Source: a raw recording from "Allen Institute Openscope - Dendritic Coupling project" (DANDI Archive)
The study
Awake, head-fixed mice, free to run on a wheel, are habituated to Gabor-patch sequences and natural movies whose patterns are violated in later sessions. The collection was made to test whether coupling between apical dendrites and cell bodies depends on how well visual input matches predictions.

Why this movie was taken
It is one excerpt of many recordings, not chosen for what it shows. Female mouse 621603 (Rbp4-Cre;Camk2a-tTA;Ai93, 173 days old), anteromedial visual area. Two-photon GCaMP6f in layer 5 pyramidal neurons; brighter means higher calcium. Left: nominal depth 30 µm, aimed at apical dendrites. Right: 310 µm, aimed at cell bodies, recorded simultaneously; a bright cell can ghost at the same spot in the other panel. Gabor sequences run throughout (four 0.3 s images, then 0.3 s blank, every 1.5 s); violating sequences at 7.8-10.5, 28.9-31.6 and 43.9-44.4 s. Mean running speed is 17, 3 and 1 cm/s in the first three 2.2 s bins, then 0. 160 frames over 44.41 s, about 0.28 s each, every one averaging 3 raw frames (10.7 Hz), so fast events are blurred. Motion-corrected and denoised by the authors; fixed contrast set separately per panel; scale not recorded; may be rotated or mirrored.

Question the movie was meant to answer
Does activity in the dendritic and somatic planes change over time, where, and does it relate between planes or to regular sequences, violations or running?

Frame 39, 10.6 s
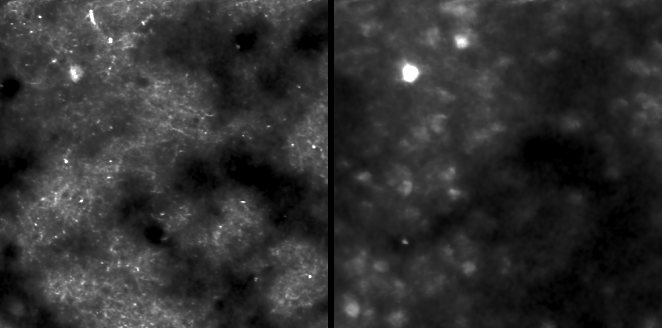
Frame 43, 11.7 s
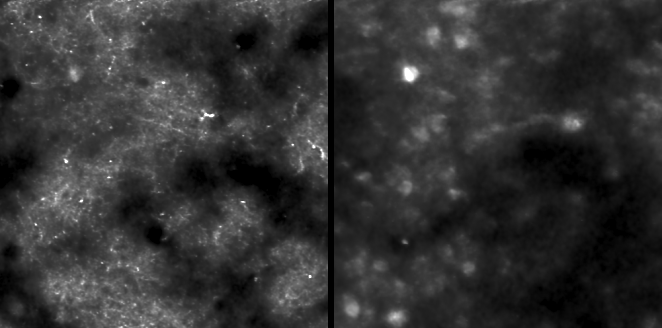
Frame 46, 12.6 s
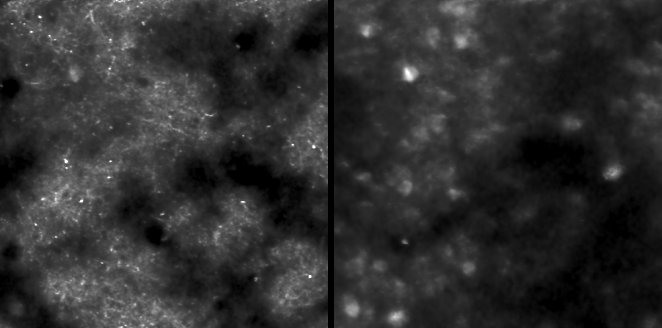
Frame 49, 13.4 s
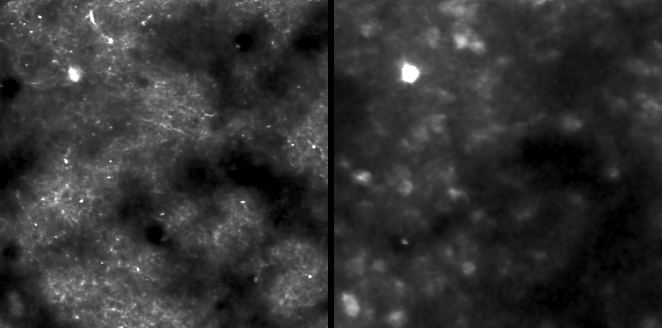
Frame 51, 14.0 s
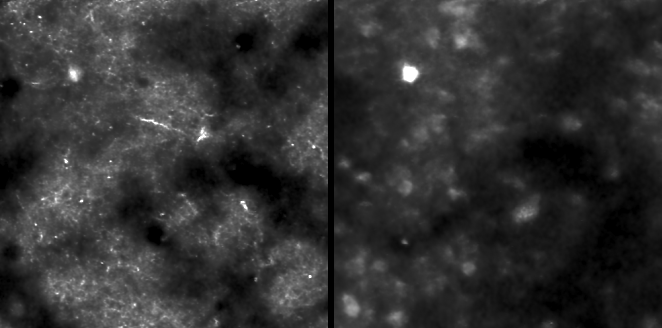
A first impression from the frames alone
The same neuron's bursts seem to recruit the tuft most during a violation and less during regular sequences. Seen: at 10.1 s, inside the first violating block, several bright points and a beaded string light around the ghost. At 14.8-15.1 s the soma also saturates, but little more than the ghost patch lights; at 20.4-20.7 s one point returns weakly. Inference: soma-tuft coupling in one cell varies between bursts of similar displayed somatic strength, in the direction that a prediction-dependent coupling would give. This is one violation burst against two regular ones. Some points at 10.1 s may belong to the neighbouring intense neuron, which is bright by 10.6 s.

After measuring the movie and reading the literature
A neuron's dendrite joins some bursts, not others
Three bursts of one deep-layer neuron in mouse visual cortex came with very different amounts of activity at one nearby point in the surface dendrite plane, but similar unevenness appears during ordinary image sequences on another day, and only one burst fell in a violation, so a link to broken predictions is untested and not supported.

A layer 5 cell body fires three strong bursts in this excerpt, one during a violating Gabor sequence. The first reader saw surface-plane points beside its ghost light most in that burst and suggested coupling that depends on prediction. That idea cannot be tested here: there is one violation burst of one cell, and in the four other movies I opened this cell has no burst clearly inside a violation.

Part of the pattern is real. One point, about 26 pixels from the cell, rises by 134 raw units in the violation burst, 3 in the second and 58 in the third. It is not crosstalk, since an equally strong ghost appears without it, and the image neither moved nor lost focus. The soma is clipped, but halo and ghost make the violation burst the smallest of the three. The beaded string that makes that burst look widespread brightens too early, bumps again later and follows a distant cell body better, so it probably belongs elsewhere. The bar under the ghost is as bright in one regular burst as in the violation burst, though the ghost overlaps it.

The same neuron was matched on two other days. Five days earlier, its point lights clearly in one of seven somatic peaks, by 148 units, together with two other branches, in a regular sequence. One day later it lights in the cell's one large burst, under a natural movie as running starts. Random active sites chosen the same way match the cell this well in under 1% of draws, so the point probably belongs to this neuron, though no connecting branch is traced.

Some measurements go against a simple account. Five days earlier a second branch lit strongly in the weakest peak, just before a violation window, and a burst with nearly the same ghost as the strongest lit nothing. Recruitment is thus graded, differs between branches and is not set by apparent burst size alone. In this movie the ratio of dendritic to somatic activity leans towards the violations, but within chance, and two of four Gabor movies lean the other way.

The best account is ordinary variation in tuft participation. Francioni and colleagues report that about 40% of somatic events attenuate towards the tuft and that visual stimulation does not alter coupling. What is left as new is a single-cell example in another area. Clipping, averaging of three frames and the short excerpt limit any ratio. Seen: the amplitudes and coincidences. Inferred: which cell owns the point. Untested: cause. Full-session, unclipped traces from this branch would decide it.

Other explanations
1. Prediction-dependent coupling, about 6%. For: the one violation burst has the largest point-A ratio (0.92). Against: n = 1 against 2; the two regular bursts already differ (0.02, 0.34); full recruitment in a regular sequence in rec_15983732. Timing, by inference: windows of 2.7 and 4.2 s fit 1.5 s sequences whose fourth image is odd, as in Gillon, so odd images fell at about 8.7-9.0 and 10.2-10.5 s; the burst starts at 9.5-9.8 s, before the second and at least 0.5 s after the first ended. A delayed response to the first is not excluded.

2. Point A belongs to another neuron or axon, about 15%. For: remote source (285,31) r 0.58; unlit in burst 2; left-panel registration across days only moderate. Against: selection-matched nulls and other branches lighting in the same frames.

3. Ghost or crosstalk: rejected for point A (about 26 px away, no counterpart in the soma plane, unlit when the ghost is as strong). Not rejected for the bar.

4. Focus or motion shift hiding the point in burst 2: tested, not supported (shift at most 0.2 px, texture and sharpness unchanged). About 1%.

5. Processing. Clipping hides true somatic peaks, averaging of 3 raw frames hides onset order and fast bursts, and the authors' denoising could smooth brief events. These could bias ratios and blur 'burst strength'; they are unlikely to create a point present in two bursts and absent in a third. A 44 s excerpt cannot show a rule.

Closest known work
Nearest: PMC6974354 (Francioni 2019; opened, passages). L5 soma and tuft imaging in awake mouse V1: about 40% of somatic events attenuate towards the tuft, mostly smaller ones; visual stimulation and running do not alter coupling. Same: somatic bursts with and without tuft signal. Differs: V1, GCaMP6s, gratings, no violations. Left as new: only that one AM cell shows this over three sessions, and that its smallest or weak bursts can recruit a branch more than larger ones.

PMC6821494 (Kerlin 2019; opened, passages): motor cortex; most dendritic transients coincide with global events; local amplitude modulation and rare independent L5 tuft events. Same: branch-level variation. Differs: area, task.

PMC10860604 (Gillon 2024; opened, passages and Methods): same type of stimulus in V1; violation responses evolve oppositely in somata and distal dendrites. Differs: no coupling within cells.

PMC13537764 (2026; opened, passages): frontal L5 tufts and somata encode differently; area and task differ.

PMC10192216 (Sci Data 2023; not opened, search only): dataset of OpenScope somatic and apical-dendrite recordings.

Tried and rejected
- String assigned to this soma: rejected as likely, because of early start, second bump, better match elsewhere, and its registered sites not following this cell in rec_15983732. Not certain: in rec_15983828 the string-57 site reaches +55 to +109 around this cell's burst, but also rises at other times.
- 10.1 s points assigned to the intense neighbour: rejected; its points light at 10.6 and 13.4 s.
- Pixelwise search for more branches in the main movie: uninformative.
- First match in rec_15983828 picked a neighbour at (34,111); corrected to (40,99), earlier values dropped.
- Frame 87-88 burst in rec_15983732 as a violation test: rejected, begins before the 24.4 s window.
- My earlier reading of near all-or-none recruitment, and that the tuft was dark in all other bursts of rec_15983732: withdrawn; the stub and curved branch respond in some of them.
- Site refinement within 4 px favours finding responses; unrefined sites in rec_15983732 still peak at frame 154 but only at +41 and +57; the refinement was matched in the null.
- Positive control: the neighbour's two branch points respond in 3 of 3 of its bursts (+165/142/113, +175/185/95).

